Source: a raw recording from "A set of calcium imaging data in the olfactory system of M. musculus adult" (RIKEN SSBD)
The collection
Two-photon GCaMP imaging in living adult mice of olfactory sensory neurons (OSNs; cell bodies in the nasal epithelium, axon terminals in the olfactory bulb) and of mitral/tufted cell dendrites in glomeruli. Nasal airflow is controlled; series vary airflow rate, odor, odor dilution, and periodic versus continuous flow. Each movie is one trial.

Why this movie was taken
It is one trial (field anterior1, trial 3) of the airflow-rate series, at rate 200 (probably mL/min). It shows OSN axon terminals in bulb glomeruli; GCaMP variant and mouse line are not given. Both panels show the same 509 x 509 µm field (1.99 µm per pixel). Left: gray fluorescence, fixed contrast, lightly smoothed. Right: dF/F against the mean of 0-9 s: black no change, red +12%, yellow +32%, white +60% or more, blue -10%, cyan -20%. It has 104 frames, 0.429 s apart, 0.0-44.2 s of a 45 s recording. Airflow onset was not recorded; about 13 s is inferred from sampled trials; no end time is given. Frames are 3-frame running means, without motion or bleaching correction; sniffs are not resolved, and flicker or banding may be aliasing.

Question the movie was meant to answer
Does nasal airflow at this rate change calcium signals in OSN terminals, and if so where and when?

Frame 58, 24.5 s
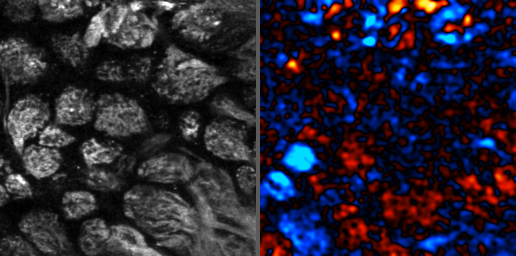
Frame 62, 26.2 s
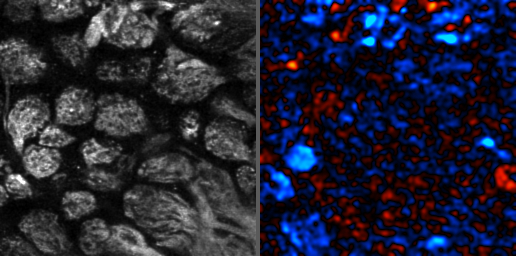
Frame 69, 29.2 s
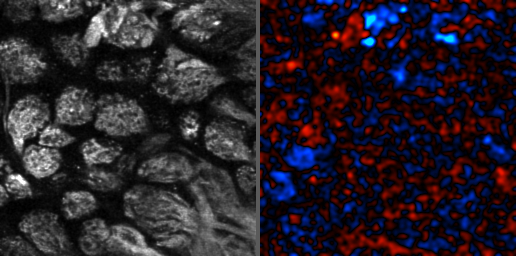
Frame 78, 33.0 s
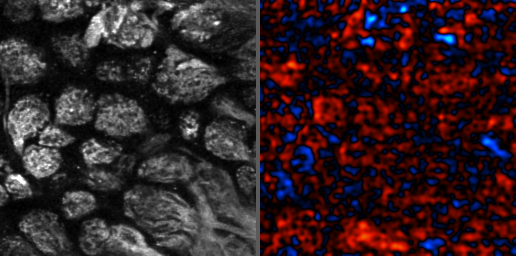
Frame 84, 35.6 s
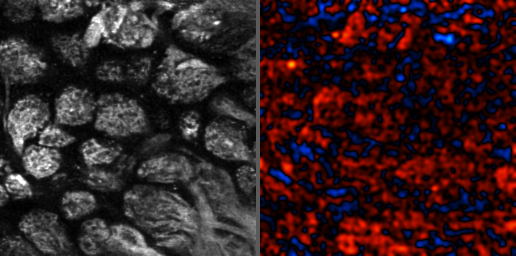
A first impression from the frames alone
Excitation ends within about 2 s, but suppression takes about 10 s to recover. Seen: excited glomeruli fall to flicker between about 23.2 and 25.3 s. The round glomerulus is still filled with a decrease at 29-31 s, then becomes a ring and fragments by about 35-36 s. Inference: one indicator that decays this fast in excited terminals is unlikely to set so slow a recovery, so a slower process is probable, such as metabotropic inhibition, slow return of tonic firing, or re-equilibration of ambient odor in mucus. Late field-wide brightening makes the exact end uncertain.

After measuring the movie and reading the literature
Air-silenced smell inputs recover slowly after airflow stops
In one imaged patch of a mouse's smell centre, nerve endings excited by nasal airflow mostly returned to rest within one to two seconds after it stopped, while the few that airflow had quietened took several seconds, in both trials examined.

Two things limit this result from the start. Its cause is untested, because no cell-body recordings, drugs, flow-duration series or second animal were available, and the test against slow calcium handling succeeds in only one of two glomeruli.

Air driven through the nose excites some olfactory input glomeruli and quietens a few. What is seen is that the quietened ones come back more slowly. I measured grayscale fluorescence and subtracted six unresponsive glomeruli. Five excited glomeruli fall together at 23.7 s, which I take as the end of flow, with time constants of 0.2-0.7 s. The round suppressed glomerulus, 28% below baseline, recovers with 3.5 s, and its edge neighbour with 3.7 s. In the one other movie, the same field at higher flow, both go deeper and recover with 3.1 and 3.5 s, against 0.4-1.25 s for excitation. That is two of two glomeruli in two of two trials.

A threshold survey of the field outside its unstable top edge agrees, with exceptions. All 10 suppressed regions keep 41-83% of their change two to three seconds after flow ends; 21 of 25 excited regions keep less. Four excited regions overlap, one a small speck that is slow in both trials.

Processing is unlikely to produce this. The three-frame average spans about 1.3 s and is in the fits, lateral motion is at most 0.2 pixel, and the round glomerulus loses fluorescence throughout while the one touching it is unchanged. Slow recovery survives with or without subtraction. An axial shift cannot be strictly excluded. 'Ten seconds' is an endpoint set by noise and drift; half recovery takes 2.5-3.8 s and the round glomerulus keeps a 4-9% residual. The ring stage is not reliable.

The reader's inference is partly supported. An indicator that clears excited terminals in about a second should not, under simple binding, need several to rise. In the round glomerulus the fall is faster than the rise in six of six fits, contrary to one slow filter. The neighbour agrees in the second trial but not in the first. Slow return of tonic firing, or re-equilibration of ambient odor, is my preferred inference over presynaptic inhibition, which an opened paper describes as largely intraglomerular.

The nearest paper I opened, PMC6768483, already reports mild suppression of sensory input by odorless flow; rare inhalation-linked suppression is also in print. What is left is the slow recovery, in one field. The likely source, Iwata et al. 2017, is not open and may already plot it.

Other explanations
1. Glomerulus-specific slow calcium clearance or buffering (S1, S2 are among the brightest), 0.25. For: one tau fits S2 in trial 200 (3 of 3). Against: S1, 6 of 6 fits, and S2 in trial 300.
2. Presynaptic GABAB/D2 inhibition in the bulb, 0.2. For: seconds-long time scale is plausible. Against: S1 is suppressed while nearby N1 and N6 are not; an opened paper says GABAB reduction of OSN responses is largely intraglomerular. Untested.
3. Movement or focus, 0.07. Lateral shift excluded; the upper field has mixed-sign slow patches in both trials, so slow local displacement does occur there and cannot be excluded for small regions. Uniform loss in S1 makes it unlikely there.
4. Shared drift, 0.03 as sole cause: slow tau survives with and without subtraction; the unresponsive mean in trial 300 is near zero from 26 to 42 s. Slow baseline fall may explain S1's unrecovered residual.
5. Flow ended later than 23.7 s, 0.03: five excited glomeruli fall together in both trials.
6. Hemodynamic shading, <0.03: the loss follows one glomerulus' outline.

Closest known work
Nearest: PMC6768483 (passages opened), OMP-GCaMP6f OSN glomeruli under clean airflow and vacuum; dorsal bulb shows 'mild response suppression' with pressure changes. Same: OSN input suppressed by odorless flow. Left as new: recovery slower than excitation decay, in one field; not in passages read.
PMC6597857 (opened): OSN terminals, inhalation-linked suppression in 3 of 72 glomeruli. Differs: single inhalations, no post-flow recovery.
PMC13116878 (opened): glomerulus-specific basal activity, partly from OSN spiking and airflow. Differs: different indicator, slow map changes.
PMC7335155 (opened): OSN inhibitory responses easier to detect in glomeruli than somata; discusses GABAB. Differs: odor mixtures.
PMC13066794 (opened): seconds-long post-odor responses in mitral glomeruli. Differs: postsynaptic, odor.
PMC4826873 (opened): PI3K-based inhibition in rat receptor neurons; a mechanism lead only.

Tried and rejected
Against my reading or dropped: 4 of 25 excited survey regions linger as much as suppressed ones. S2 in trial 200 fits a symmetric filter. S1's earlier zero-asymptote asymmetry (rise 5.9 s) was inflated by its residual; with free drift it is 3.4-4.0 s. S1 does not fully recover. Without neuropil subtraction the asymptote is uncertain (tau up to 7.4 s). Upper-field suppressed patches are slow too (tau 2.7-30 s) but likely include movement and were not counted.
Ring-then-fragment: not reliable. Hidden suppression under excitation in S3: its positive phase is spill from the bright corner glomerulus. E6 undershoot -5% in trial 200 is only -1 to -2.5% in 300. Dark-pixel rise (up to 15%) is at tiny absolute level and was not used.
Processing: 3-frame averaging blurs by about 1.3 s and was included in the fits; it cannot make tau 3 s from 0.8 s. Display clipping touches about 0.1% of pixels and would prolong excited decay, so is conservative. Gamma was inverted; an unsubtracted offset scales amplitude, not tau. Color-panel scaling was not used. One optical plane, so axial movement is not strictly testable.

